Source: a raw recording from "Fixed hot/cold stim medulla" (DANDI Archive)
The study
The authors use two-photon calcium imaging in live larval zebrafish while the water flowing past them is warmed and cooled, and ask how neurons of the medulla represent hot and cold stimuli.

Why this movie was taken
It is one of many. Optical planes through the hindbrain were recorded one after another, each during its own run of the same temperature sequence. This is plane index 2 of fish 95 (6 days post fertilisation, nac -/-; Elavl3-H2B:GCaMP6s), aimed at the medulla; neighbouring regions may be in the field. The indicator is in neuronal nuclei: each small spot is a nucleus, brighter when its neuron is active. One grey panel, 171 frames, each a 6.3 s average, 0-1068 s; 0.893 µm per pixel. Approximate temperatures: 24.7 °C to 31 s; 18.6 at 79 s; 25.0 at 105 s; 24.0 at 137 s; 30.2 at 160 s; 28.7 at 195 s; 33.8 by 226 s; 32.4 at 252-318 s; 18.3 at 415 s, held to 499 s; 25 at 545-627 s; 32 at 658-735 s; 25 at 811-867 s; 18 at 922-971 s; 28.9 at 1019 s; 25.4 at 1052 s; 29.4 at 1068 s. Averaging hides fast events. Contrast is fixed; motion and bleaching are uncorrected, and the focal plane can drift. The picture may be rotated or mirrored. Not chosen for its content; it may be uneventful.

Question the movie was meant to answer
Does the fluorescence of nuclei in this plane change with water temperature and, if so, which nuclei, where and when?

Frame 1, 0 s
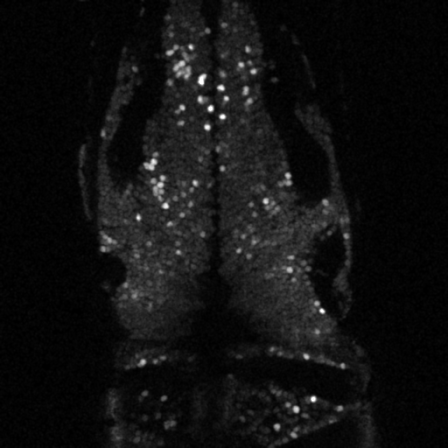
This is the hindbrain of a 6-day-old zebrafish larva, seen in a single optical plane: two halves of medulla flank a dark midline, and the tissue tapers toward what is probably the spinal cord. The broad end probably faces the head, where rows of nuclei across a dark gap may belong to the cerebellum or midbrain; this plane alone cannot settle that.

In fish, skin temperature reaches the brain largely through trigeminal and other somatosensory neurons, whose signals hindbrain circuits turn into swimming and turning commands. Firing opens calcium channels, calcium reaches the nucleus, and H2B-tethered GCaMP6s brightens there with a rise and decay lasting seconds. The experiment warms and cools the water to ask which neurons follow heat, cold, or the change itself.

At about 24.7 °C, before the first large cooling, most medullary nuclei are dim and a scattered minority is bright. These gather in the narrow caudal medulla, beside the midline, and in lateral groups on both sides, roughly paired but fuller on one side, perhaps because the plane is tilted. They may be tonically active neurons or simply cells with more indicator; one frame cannot separate these, so this serves as the baseline.

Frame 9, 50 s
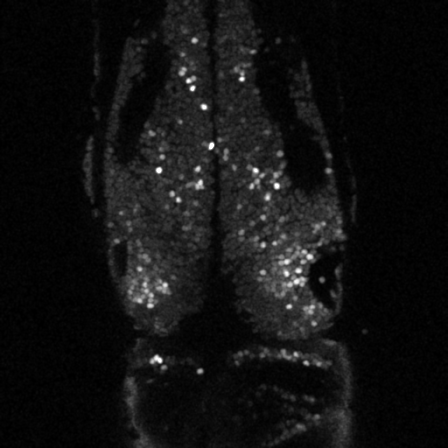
Neurons in the lateral part of the broad, probably rostral, medulla are becoming active on both sides as the water starts to cool. Their nuclei are modestly bright at 25 s, brighter by 31 s on the fuller side, and by 44-50 s form two dense clusters, while most medullary nuclei stay dim. The tissue outline holds steady from about 25 s, so this rise probably reports nuclear calcium. The gradual recruitment would suit cold-driven input, perhaps relayed from trigeminal afferents, but the first brightening comes at or just before the recorded cooling, so spontaneous or swim-related activity remains possible. Rewarming after 79 s will help test this.

A few nuclei beside the midline and across the rostral gap also brighten by 50 s, whereas the brightest midline nucleus barely changes after 19 s.

The 0 s frame is a poor baseline: tissue moved through the focal plane until about 20 s, so losses of caudal bright nuclei cannot be read as silencing; 25 s is a better reference.

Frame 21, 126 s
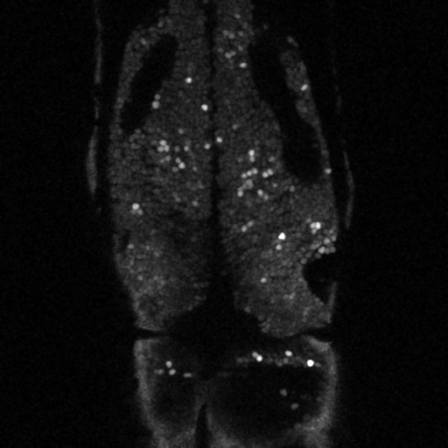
The lateral rostral neurons now look cold-responsive: their calcium climbs as the water cools, is strongest in both clusters at 63-75 s near the 18.6 °C low, fades by 88 s during rewarming, and is largely gone by 101 s. The tissue outline at 101 s closely matches that at 50 s, so this fall is probably real silencing. It makes spontaneous activity less likely, though one cycle cannot exclude swimming evoked by cold. Nor can it separate a response to cold from one to falling temperature; the later cold hold should help.

A smaller paired group beside the midline, just caudal to the clusters, joins by 63 s and stays bright at 88 s, perhaps a later relay or premotor stage, though tissue shifts at 88 s. By 101 s, more mid-medullary nuclei glow on the fuller side than at 50 s, making them candidates for rewarming responses.

From 113 s the focal plane changes, reshaping cavities and rostral tissue, so the sparser pattern at 126 s cannot be read as further silencing.

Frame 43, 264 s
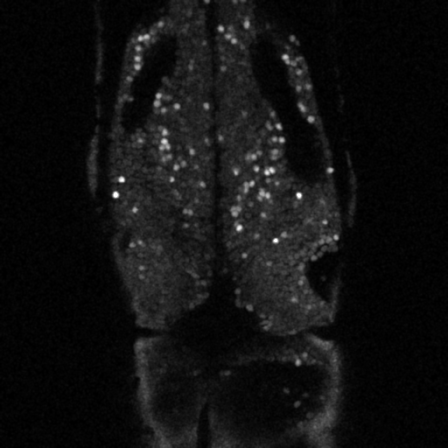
Warming now recruits a different neuronal population from the rostral cold clusters. Narrow caudal strips lateral to the dark ovals, nearly silent at 151 s, light up on both sides from 163 s as the water reaches 30 °C. Those ovals are probably neuropil, dark because the indicator is nuclear, rather than the cavities named earlier. The mid-medullary column on the fuller side also gains neurons, from about 13 bright nuclei at 126-163 s to about 20 at 214-239 s near the hottest water; its partner gains much less.

The focal plane moves between 163 and 207 s, but outlines match well at 126, 220 and 264 s, and the strips are still bright at 226-264 s, so their activation is real. The fuller-side column eases slightly by 264 s near 32 °C, which may be adaptation or the slight cooling; heat-evoked swimming remains possible.

The rostral lateral territory is not silent either: a small group opposite the fuller side flares at 214 s, and neurons around the lateral cavity are bright at 219-238 s.

Two neurons near the midline, bright at 151 s, dim by 182 s, recover at 201-207 s just after the water dipped to 28.7 °C, and dim again by 219 s. Heat may suppress them, though the plane moves too. The row across the rostral gap is also dimmer by 220 s. Two lateral neurons become very bright only late in this interval, so they may be spontaneously active.

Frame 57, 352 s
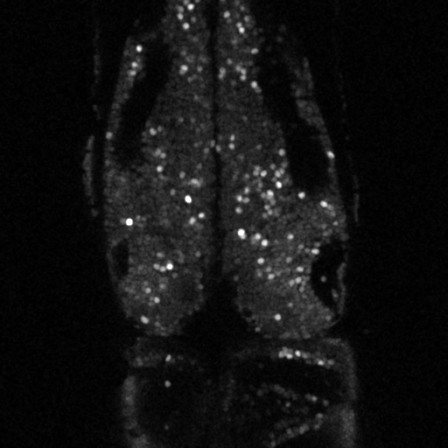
Mid-medullary neurons hold their heat-associated activity through the plateau, while the caudal strips do not. From 276 to 320 s, with the outline fairly steady, the curved chain on the fuller side brightens rather than fades, and paramedian cells opposite stay active, which weakens the idea of adaptation for these cells. The strips thin to a few cells by 289 s at a constant 32.4 °C; they may adapt, but the plane moved between 264 and 289 s.

At 282 s many neurons fire together for a single 6.3 s average. Both mid-medullary columns and both sides of the narrow caudal medulla brighten, raising the number of bright medullary nuclei from about 87 to 129, and they fall back to 72 by 289 s with the outline steady. Constant temperature makes a brief swim or spontaneous volley likelier than a thermal response.

Once cooling begins after 318 s, a different pattern emerges. By 339 s, while the outline is still similar, neurons beside the midline in the narrow caudal medulla brighten on both sides; more are bright by 352 s, along with scattered rostral groups and the row across the gap. Falling temperature may drive them before the water is truly cold, or swimming may. But the plane has clearly shifted by 352 s, so neither the rostral gains nor the chain's fading is secure.

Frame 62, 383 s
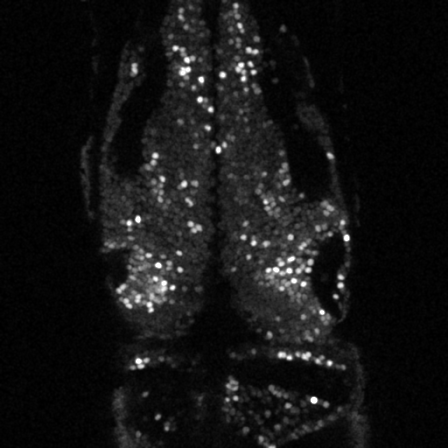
The rostral lateral neurons are being recruited again by cooling, repeating their response to the first cold pulse. The cluster opposite the fuller side brightens from 358 s and is dense by 364 s; its partner follows clearly by 371 s, and both intensify through 383 s. If cooling is roughly linear, they turn on near 26 °C, whereas they were largely silent at about 25 °C during rewarming at 101 s. This suggests sensitivity to falling temperature, perhaps alongside cold itself, but swimming remains possible.

Paramedian neurons in the caudal medulla also gain activity on both sides, and by 377 s a file of cells beside the midline joins them, perhaps a premotor output.

The heat-associated chain on the fuller side fades as the clusters rise, as expected for heat-driven cells, while some mid-medullary neurons opposite stay bright. The lateral cavity reshapes and new nuclei appear across the gap, so focal drift contributes, making the chain's loss less secure than the paired recruitment.

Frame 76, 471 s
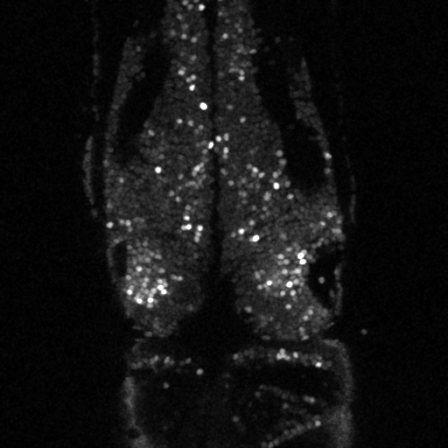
The rostral lateral clusters respond to cold itself as well as to cooling. Both intensify to about 415 s, when the water reaches 18.3 °C with the outline steady, and many of their neurons are still bright at 440 s, 25 s into the hold. After the first pulse the clusters went largely dark within about 25 s of rewarming, so lingering indicator signal alone is unlikely to explain this. Sustained swimming in cold remains possible.

The paired paramedian group just caudal to the clusters strengthens by 415 s, later than the clusters, and several of its neurons persist to 471 s. This repeats its late joining in the first pulse and fits a downstream stage, though not proof of one. A compact mid-medullary group on the fuller side also peaks around 415-427 s, so that region is not purely heat-driven.

By 459-471 s the clusters and caudal paramedian neurons are dimmer, perhaps adapting, but cavities and rostral tissue have changed since about 440 s, so focal drift may account for much of this.

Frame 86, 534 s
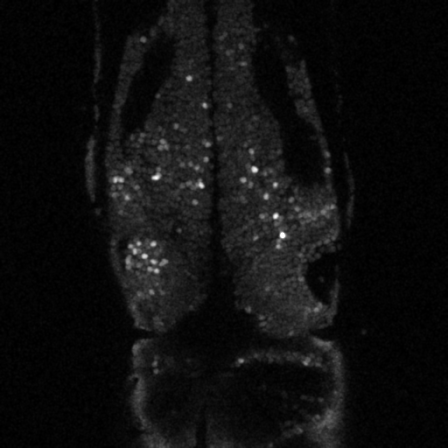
Rewarming silences the cold-active neurons, which had stayed active through the cold hold. Both rostral lateral clusters remain dense at 484-490 s, about 70 s after the water reached 18.3 °C, so the adaptation suggested at 471 s is at most partial. After the hold ends at 499 s, they dim from 503 s and are much weaker by 521 s. The paramedian group just caudal to them still glows at 503 s, then fades by 521 s, as do many caudal medullary cells. The outline stays steady to 521 s, making this loss secure.

If warming is roughly linear, the clusters fade near 21-22 °C, though they turned on near 26 °C during cooling. Direction of change therefore probably matters alongside cold, with rewarming perhaps withdrawing excitation or adding inhibition; reduced swimming remains possible.

Some mid-medullary neurons persist through 521 s. By 534 s the plane has shifted, so the new lateral nuclei and the compact cluster on one side cannot be called warming responses.

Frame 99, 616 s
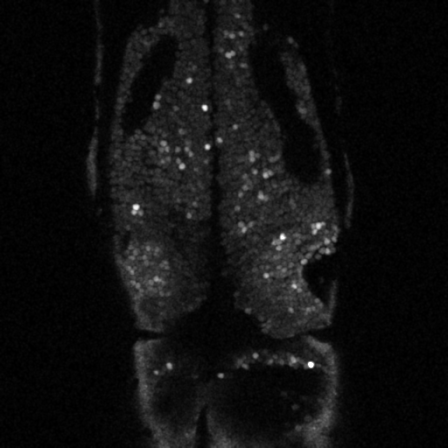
With the water back at 25 °C, the cold-linked rostral lateral neurons are partly active again. The one-sided cluster seen at 534 s thins by 547 s and is nearly lost by 559 s, but the plane settles over the same period, so this is not secure silencing. From 559 s the outline is much steadier. Neurons around the lateral cavity then brighten gradually, clearly by 603 s and more at 616 s, while the opposite cluster recovers more weakly from 591 s.

No temperature change drives this rise. These cells were also modestly active at about 24.7 °C before the first cooling, so they may have a resting drive that rewarming suppresses and that returns at steady temperature. Spontaneous activity, swimming or residual drift could also explain it.

Mid-medullary neurons stay active on both sides throughout the 25 °C hold, so their firing does not require hot water. A few midline neurons are brighter by 616 s, and one in the row across the gap stays bright from 578 s.

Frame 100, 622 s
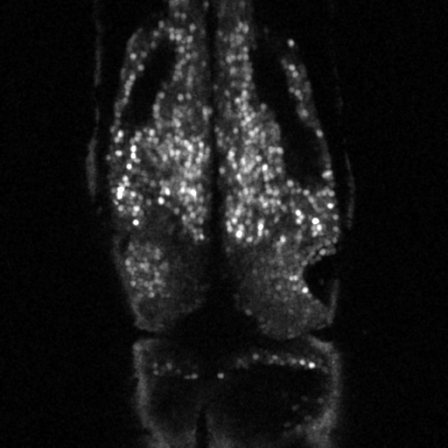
Much of the medulla fires together in a single burst. Within one 6.3 s average the number of bright medullary nuclei rises from about 50 to about 220, on both sides, from the narrow caudal end and the strips beside the neuropil to a fairly sharp rostral limit. Outer outlines and the row across the gap match closely, so focal drift alone cannot explain a gain this broad. The water is still near 25 °C, with recorded warming beginning only about 5 s later, and other planes of the same fish given the same sequence show no burst at this moment, so temperature is not an obvious trigger.

Such synchrony probably reflects a strong swim or struggle, with motor and brainstem circuits recruited together. Nuclei are smeared along the body axis in this frame, which fits tissue movement. A startle or seizure-like discharge is possible. Several isolated cells near the midline look dimmer, but smearing spreads their light, so inhibition cannot be inferred from this frame.

The rostral lateral clusters change little, which weakens swimming as the explanation for their cold responses. The mid-medullary columns join strongly, so their heat-associated activity may be partly motor.

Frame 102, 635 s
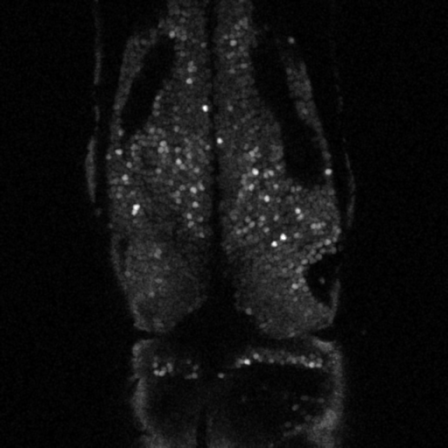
The medulla-wide burst is ending, and most of its calcium clears over about 13 s. At 628 s many neurons are still bright, including both sides of the narrow caudal medulla; by 635 s most are dim while the outer outline stays similar, with a small residue in the mid-medullary columns. One brief volley, with nuclear calcium and GCaMP6s decaying over seconds, would explain this. It fits a short swim or struggle and argues against a prolonged seizure-like discharge.

Two isolated midline neurons that looked dimmer in the burst frame are both sharp and bright again by 628 s, when the smearing has gone. Movement blur therefore explains their dimming at least as well as inhibition does.

The dense rostral lateral cluster thins by 628 s and is nearly silent by 635 s, while neurons around the opposite cavity dim less. Its loss resembles the earlier rewarming response, but starts about as warming begins and while the plane moves, so post-burst inhibition or a focal change is also possible. Scattered mid-medullary neurons remain active; it is too early to attribute them to heat.

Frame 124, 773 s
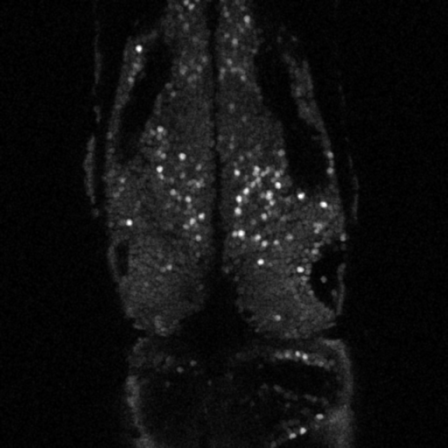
Warming recruits the heat-associated population again. By 660 s, near 32 °C, neurons light the caudal strips beside the neuropil on both sides, almost dark at 635 s, and the fuller-side mid-medullary column strengthens. The plane moves as they appear, but two comparisons exclude drift: the strips are still active at 729-748 s, when the outline again matches 635 s, and at 678-710 s they hold about eight bright nuclei a side in nearly the same plane that showed none or one during the 25 °C hold. A weaker, brief rise spreads through the medulla at 660 s, but no burst like that at 622 s occurs, so sustained heat input is likelier than one swim. The curved chain still glows after cooling begins at 735 s.

Both isolated midline neurons dim at 660-684 s and then fluctuate, and the more rostral regains roughly its 25 °C level by 735-748 s while the water is still near 32 °C. Heat suppression is therefore at most partial or transient.

Lateral rostral neurons are not purely cold-responsive: some brighten on both sides during the hot hold. By 748 s the group opposite the fuller side goes dark while its counterpart brightens, which fits independent or spontaneous activity better than a shared cooling response.

By 773 s paramedian caudal neurons appear bright again, as in earlier cooling, but the plane has clearly shifted, so this and the fading strips are insecure.

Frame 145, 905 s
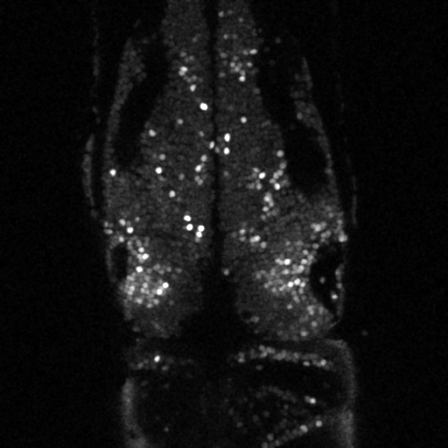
The rostral lateral clusters respond to falling temperature and partly adapt when the fall stops. Both are recruited by 792 s and denser at 817 s, as 32 °C water reaches 25 °C. Through the hold at 25 °C they fade, most clearly at 861 s, then rebuild at 880 s after cooling resumes and are dense by 905 s. The plane creeps over this time, but in one direction from 829 to 880 s, so it cannot account for a fade followed by a recovery. A simple cold threshold cannot explain fading at constant temperature, though cold probably adds to the response.

The paramedian group just caudal to the clusters behaves differently: four neurons opposite the fuller side are quiet at 829-880 s, bright by 892 s near 22 °C and very bright by 905 s, with weaker partners. In the earlier falls they also joined near 20-22 °C. They may need deeper cold or stronger cluster input, which fits a downstream stage; a swim could also recruit them.

Caudal paramedian neurons peak around 817 s, thin by 842 s and partly return by 905 s. The heat-associated chain thins as the water cools, but some members persist, so they are not purely heat-driven.

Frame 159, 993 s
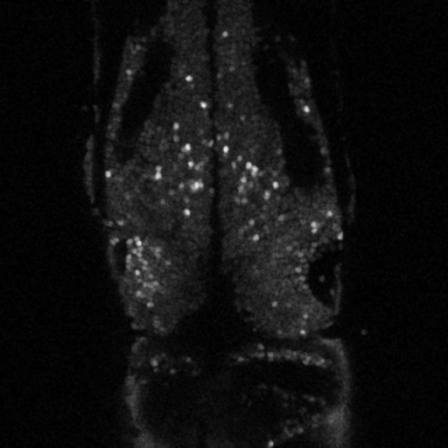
Both cold populations respond at full strength in this third cold episode, then fall off in different ways. The rostral lateral clusters peak around 917-936 s, as the water reaches 18 °C, and weaken by 949-961 s while it stays there. The outline is steady, so this supports adaptation after cooling stops, with a sustained cold component remaining.

The paired paramedian group just caudal to them stays very bright through 961 s, especially opposite the fuller side, though display saturation could hide some decline. It therefore does not simply copy cluster output. It may integrate that input over time or receive its own cold drive. Caudal paramedian neurons are also strongest around 917-936 s and thin more slowly.

After warming begins at 971 s, all three groups dim by 980 s with little tissue shift, repeating the earlier rewarming suppression. By 993 s the cluster on the fuller side is nearly dark, while its partner keeps some activity. However, the neuropil and cavities have changed shape, so neither this asymmetry nor the newly bright mid-medullary and lateral-strip neurons can be securely attributed to warming.

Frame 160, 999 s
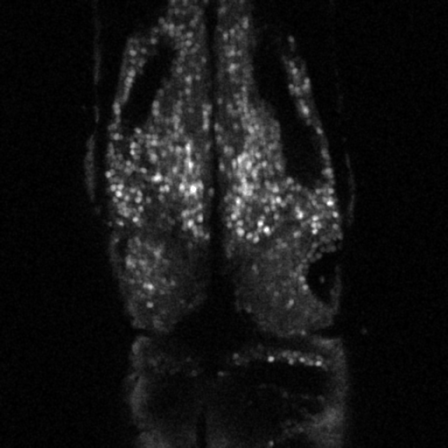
Much of the medulla fires together a second time, closely repeating the burst at 622 s. Within one 6.3 s average the number of bright medullary nuclei rises from about 60 to about 210 on both sides, from the narrow caudal medulla and the strips beside the neuropil through the mid-medullary columns, stopping at the same rostral limit. The same territory being recruited twice points to a shared brainstem network, probably driving a strong swim or struggle. Some tissue has shifted, notably around one lateral cavity, but the outer outline holds, so drift cannot explain so broad a gain.

This burst comes during the fastest warming of the sequence, about 0.3 °C per second out of the cold, when the water is near 26-27 °C. Recordings of other planes in this fish, and of a second fish given nearly the same sequence, show a burst in the very same 6 s, whereas a third fish warmed more slowly shows none. The burst at this moment is therefore probably evoked by the rapid warming, or by another event tied to it, rather than spontaneous like the first appeared to be.

The rostral lateral neurons again do not join: their remaining activity is blurred but hardly changed, which further separates their cold responses from swimming. Several isolated neurons near the midline look dimmer, but nuclei are smeared along the body axis, so inhibition cannot be claimed. Heat-specific recruitment cannot be judged until the burst clears.

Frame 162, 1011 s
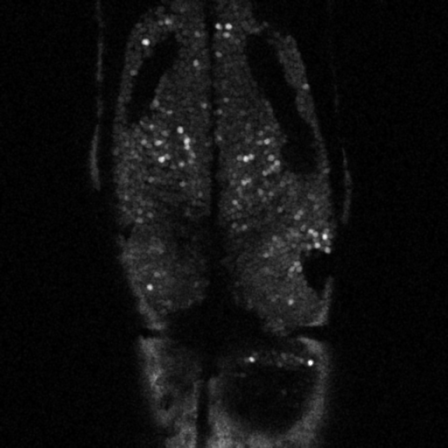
The second medulla-wide burst is ending. Its neurons are still nearly as active at 1005 s as at 999 s, especially in the mid-medulla opposite the fuller side, and by 1011 s most are dim. The outline is similar between the last two frames, so this loss is secure; calcium falls almost to baseline within one 6.3 s average, at least as fast as after the first burst. The earlier dimming of the caudal strips, between 999 and 1005 s, is less secure because the plane shifted. A short volley again fits a brief swim or struggle rather than a prolonged discharge.

Scattered mid-medullary neurons stay active on both sides while their neighbours fall silent. They may carry the heat response or simply ongoing activity. The caudal strips, a clearer mark of earlier heating, are nearly dark although the water is near 28 °C and the plane resembles that in which they shone at 30 °C and above, so they probably need hotter water or longer warming.

A compact group just caudal to the lateral cavity stands out by 1011 s as the burst fades. This may be a post-burst or warming response, but residual tissue movement is possible. The opposite rostral cluster remains weak, consistent with suppression by rewarming.

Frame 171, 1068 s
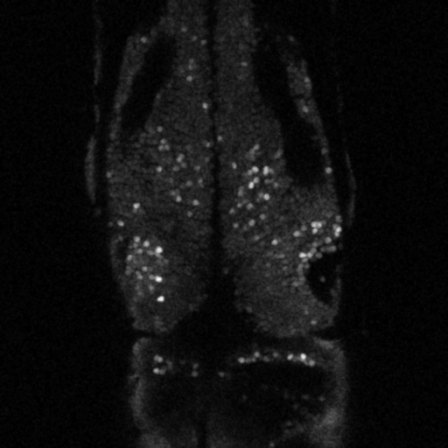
Cooling from about 29 to 25 °C recruits only a few rostral lateral neurons opposite the cavity. They are sparse at 1018 s, edge up at 1030-1043 s while the outline is steady, and reach about eleven bright nuclei at 1049 s, far fewer than in the deep coolings. The plane begins to move at 1049 s, so part of that last gain may be displacement. The response is compatible with sensitivity to falling temperature, but is too small and too mixed with drift to establish it. The caudal paramedian neurons gain little, and the group just caudal to the clusters is not recruited.

The neurons around the cavity do the opposite: they stay active to 1030 s and are almost silent by 1043 s, with the outline steady, as the water cools. The two sides therefore probably mix cell types or drives.

A few neurons across the rostral gap are very bright at 1024-1037 s with the outline steady, then fade by 1043 s, probably a local spontaneous event.

Mid-medullary neurons remain active throughout, without a third burst, and the caudal strips stay nearly dark below 29 °C. By 1068 s the water warms again, but the cavity and gap have changed shape, so the cavity group's return and the cluster's persistence cannot be attributed to warming.

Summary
In larval zebrafish, skin temperature reaches the hindbrain mainly through trigeminal and other somatosensory neurons, and medullary circuits probably help turn it into movement. Nuclear GCaMP6s shows distinct populations here. Rostral lateral clusters, dim at 25 s, rise during cooling and peak near the cold low (63-82 s). They rise again from about 358 s, peak at 415 s, persist more weakly through the cold hold to 490 s, and fade by 521 s on rewarming. They respond once more from 792 s, weaken at steady 25 °C (861 s), and peak at 917-936 s. A paramedian group just caudal to them joins later, near 20-22 °C (57-63, about 402 and 892 s), perhaps as a downstream stage. Heating above about 30 °C recruits caudal strips beside the neuropil (163-264 s; 660-748 s) and, more on one side, a mid-medullary column; column neurons also fire at 25 °C and in deep cold. At 622 and 999 s most of the medulla fires together, and its calcium largely clears within about 13 s, probably during strong swims or struggles; a weaker volley occurs at 282 s. The focal plane moves with the stimulus, lagging the rate of temperature change by about 40 s, so only frames matched in plane can be compared.

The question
Yes for several groups. Cold responses are the clearest: both rostral lateral clusters brighten in three large coolings (63-82, 364-415, 880-936 s) and dim on rewarming (101, 521, 980 s), mostly with a similar outline, and lateral cold clusters recur in another plane of this fish and in a second fish. Fading during the 25 °C hold (817-861 s) shows sensitivity to falling temperature, while activity through the 18 °C hold (440-490 s) shows a cold component. The caudally adjacent paramedian group prefers deeper cold. The best heat response is in the caudal strips: in nearly the same plane they hold about six to eight bright nuclei a side in hot water (182-208, 678-710 s) but none or one at 25-29 °C (552-610, 1011-1043 s). The mid-medullary columns are less selective. Single-cell tuning, weak responses and purely motor activity cannot be settled without registration and swim recordings; 352, 534, 773 and 1068 s are compromised by plane shifts.

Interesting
1. The medulla-wide bursts at 622 and 999 s recruit much the same territory but largely spare the rostral lateral clusters. This suggests a shared motor or arousal network separate from cold-responsive cells. The first has no counterpart in other recordings; the second falls in the same 6 s in other planes of this fish and in a second fish, but not in a third warmed more slowly, so rapid warming out of the cold, or something tied to it, probably evokes it. The bursts are secure; their motor meaning is probable. Tail-motor-nerve recording with faster imaging and varied warming rates would test it.

2. Several isolated midline neurons look dimmer in both bursts, and two are back by 628 s after the first. The burst frames are smeared along the body axis, so movement blur is enough to explain this; confidence in inhibition is low. Faster registered volumetric imaging or voltage recording could separate the two.

3. The paired rostral clusters are not always matched. Between 1030 and 1043 s, neurons around the cavity fall silent with the outline steady while the opposite cluster edges up; both are partly active at 616 s without temperature change. Each may mix sensory, spontaneous and lateralised cells. Confidence is moderate, since a tilted, moving plane samples the sides differently. Repeated cycles in registered volumes, with one-sided trigeminal ablation, would test this.

